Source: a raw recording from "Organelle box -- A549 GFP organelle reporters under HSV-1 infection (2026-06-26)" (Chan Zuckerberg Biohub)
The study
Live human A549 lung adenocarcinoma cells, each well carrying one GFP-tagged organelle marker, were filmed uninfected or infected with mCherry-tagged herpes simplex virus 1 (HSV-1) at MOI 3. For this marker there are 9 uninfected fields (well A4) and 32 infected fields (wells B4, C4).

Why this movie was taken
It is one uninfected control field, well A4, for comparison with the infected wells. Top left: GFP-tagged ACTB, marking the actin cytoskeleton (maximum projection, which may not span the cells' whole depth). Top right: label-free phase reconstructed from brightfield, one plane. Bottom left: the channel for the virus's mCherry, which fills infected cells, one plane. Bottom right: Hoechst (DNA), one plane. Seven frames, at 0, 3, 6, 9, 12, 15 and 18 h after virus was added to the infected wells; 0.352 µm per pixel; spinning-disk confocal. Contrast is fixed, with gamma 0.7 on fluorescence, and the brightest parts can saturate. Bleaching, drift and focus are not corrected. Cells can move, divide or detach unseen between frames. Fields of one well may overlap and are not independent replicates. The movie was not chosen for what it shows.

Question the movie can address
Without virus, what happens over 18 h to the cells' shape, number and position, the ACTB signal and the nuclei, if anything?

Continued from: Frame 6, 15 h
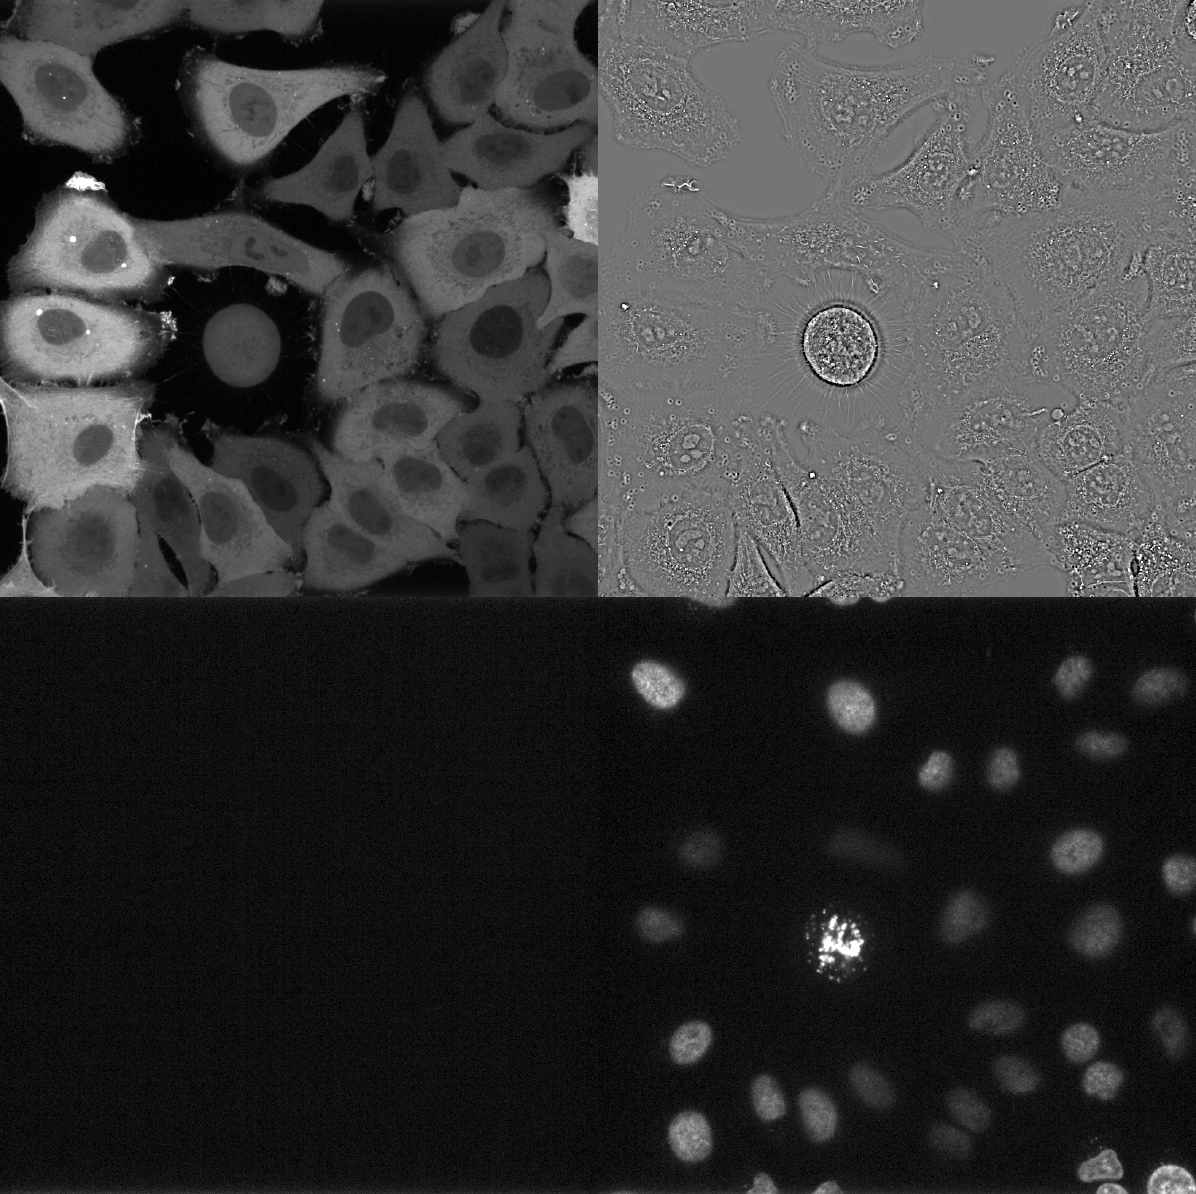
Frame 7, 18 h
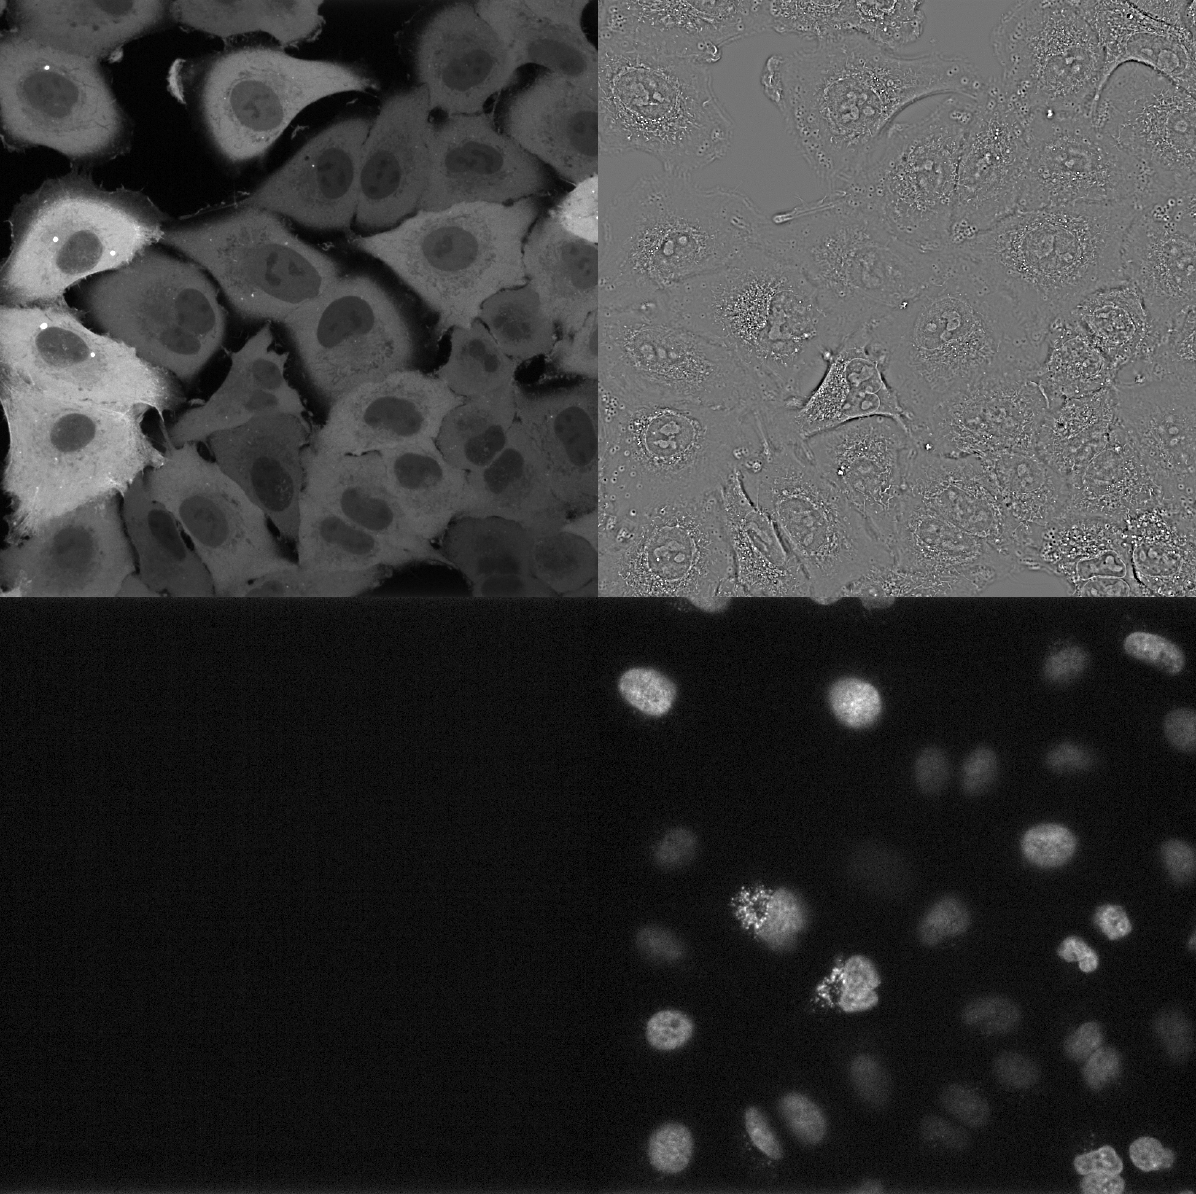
The central binucleate cell has completed mitosis and divided in two. Its sphere is replaced by two respread cells whose nuclei lie about 35 µm apart, each with decondensed chromatin and a share of the Hoechst puncta, so the puncta behave like vesicles partitioned at division. Each daughter has a lobed or double nucleus, one large and one small in the upper cell. The two daughters hold similar total Hoechst in this plane, so no gross inequality shows between them. Probably the pooled, doubled chromosome set reassembled in separate groups, or a few chromosomes missegregated, as in other binucleate cells (PMC5355243); the spindle itself was not seen.

To the right, two small, granular cells with compact nuclei, one bilobed, occupy the place of one larger cell, so it probably divided too. The stretched cell has broadened and regained a clearer ACTB-excluding nucleus without dividing, which leaves brief envelope leakage or flattening.

Neighbours and daughters have largely filled the cleared space, and the bright pair has lost its ruffles. Over 18 h, cover of the field by ACTB-positive cells rose from roughly 57% to 86%, and nuclei wholly in view from the low twenties to about thirty, mainly through division, with no collective ACTB change, clear death or viral signal.

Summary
A549 cells crawl, adhere and divide by remodelling a shared pool of β-actin: assembly at free edges drives protrusion, while myosin probably drives retraction and mitotic rounding. From 0 to 6 h the cells mainly reshaped. Ruffles formed and vanished within hours, and one bright cell's nucleus advanced about 11 µm before the cell spread evenly and the nucleus slid most of the way back by 9 h. At 9 h one cell was in late anaphase and another had rounded, probably in prometaphase. By 12 h the anaphase daughters had respread, other pairs had appeared where single cells had been, and a further cell was in metaphase, held by retraction fibres. At 15 h its probable daughters had separated along the predicted spindle axis, and the central binucleate cell was a mitotic sphere. By 18 h that sphere had become two respread cells with lobed or double nuclei. Daughters and neighbours filled most of the cleared space. The tagged actin stayed largely diffuse and cytoplasmic, concentrating transiently at ruffles and fine spikes.

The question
This field answers the question partly. Without virus, the cells changed shape repeatedly, moved modestly and proliferated. Nuclei wholly in view rose from the low twenties at 0 h to about thirty at 18 h, mainly by division, though some cells crossed the edges, and ACTB-positive cells went from covering roughly 57% of the field to roughly 86%. Mitosis is direct at 9, 12 and 15 h; other divisions are inferred from paired cells at 12, 15 and 18 h. ACTB showed no collective redistribution; its mean over cell area fell about 15% by 9 h and then held, which bleaching or cell spreading could produce. Nuclei remained interphase outside mitosis, with no clear death, and the viral channel stayed at background. A second field of this well also filled in without viral signal. Three-hour gaps hide tracks and mitotic durations, and one field cannot represent the well or quantify any viral effect.

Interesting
1. The binucleate cell entered one shared mitosis and produced two cells with lobed or double nuclei (12, 15, 18 h). This could mean multipolar or lagging chromosome segregation in a tetraploid cell, or chromosomes that simply re-formed nuclei in separate groups. Binucleate bronchial and mesothelial cells missegregate chromosomes in both bipolar and multipolar divisions (PMC5355243), but the two daughters here hold similar total Hoechst in the focal plane. Division is nearly certain, missegregation an open guess. Imaging tagged histone and tubulin every few minutes, then counting chromosomes, would test it.

2. Hoechst puncta followed that cell's turning nuclei and appeared in both daughters, where they overlie a cluster of granules in phase. They could be lysosomes accumulating dye, or cytoplasmic DNA. Inheritance is likely, identity uncertain. LysoTracker, DNase treatment after fixation and a no-Hoechst control would separate these.

3. The stretched cell's nucleus lost nearly all its ACTB exclusion: nuclear signal was 0.5–0.6 of the perinuclear level at 3–9 h, 0.7 at 12 h, 0.9 at 15 h and back to 0.7 at 18 h, with no division. This could be brief envelope rupture as the cell squeezed along its neighbours, or just a flattened nucleus projected with overlying cytoplasm; its outline broadened throughout, which favours flattening. Confidence in rupture is low. A nuclear-import reporter with BAF (a rupture marker) and full z-stacks would decide.

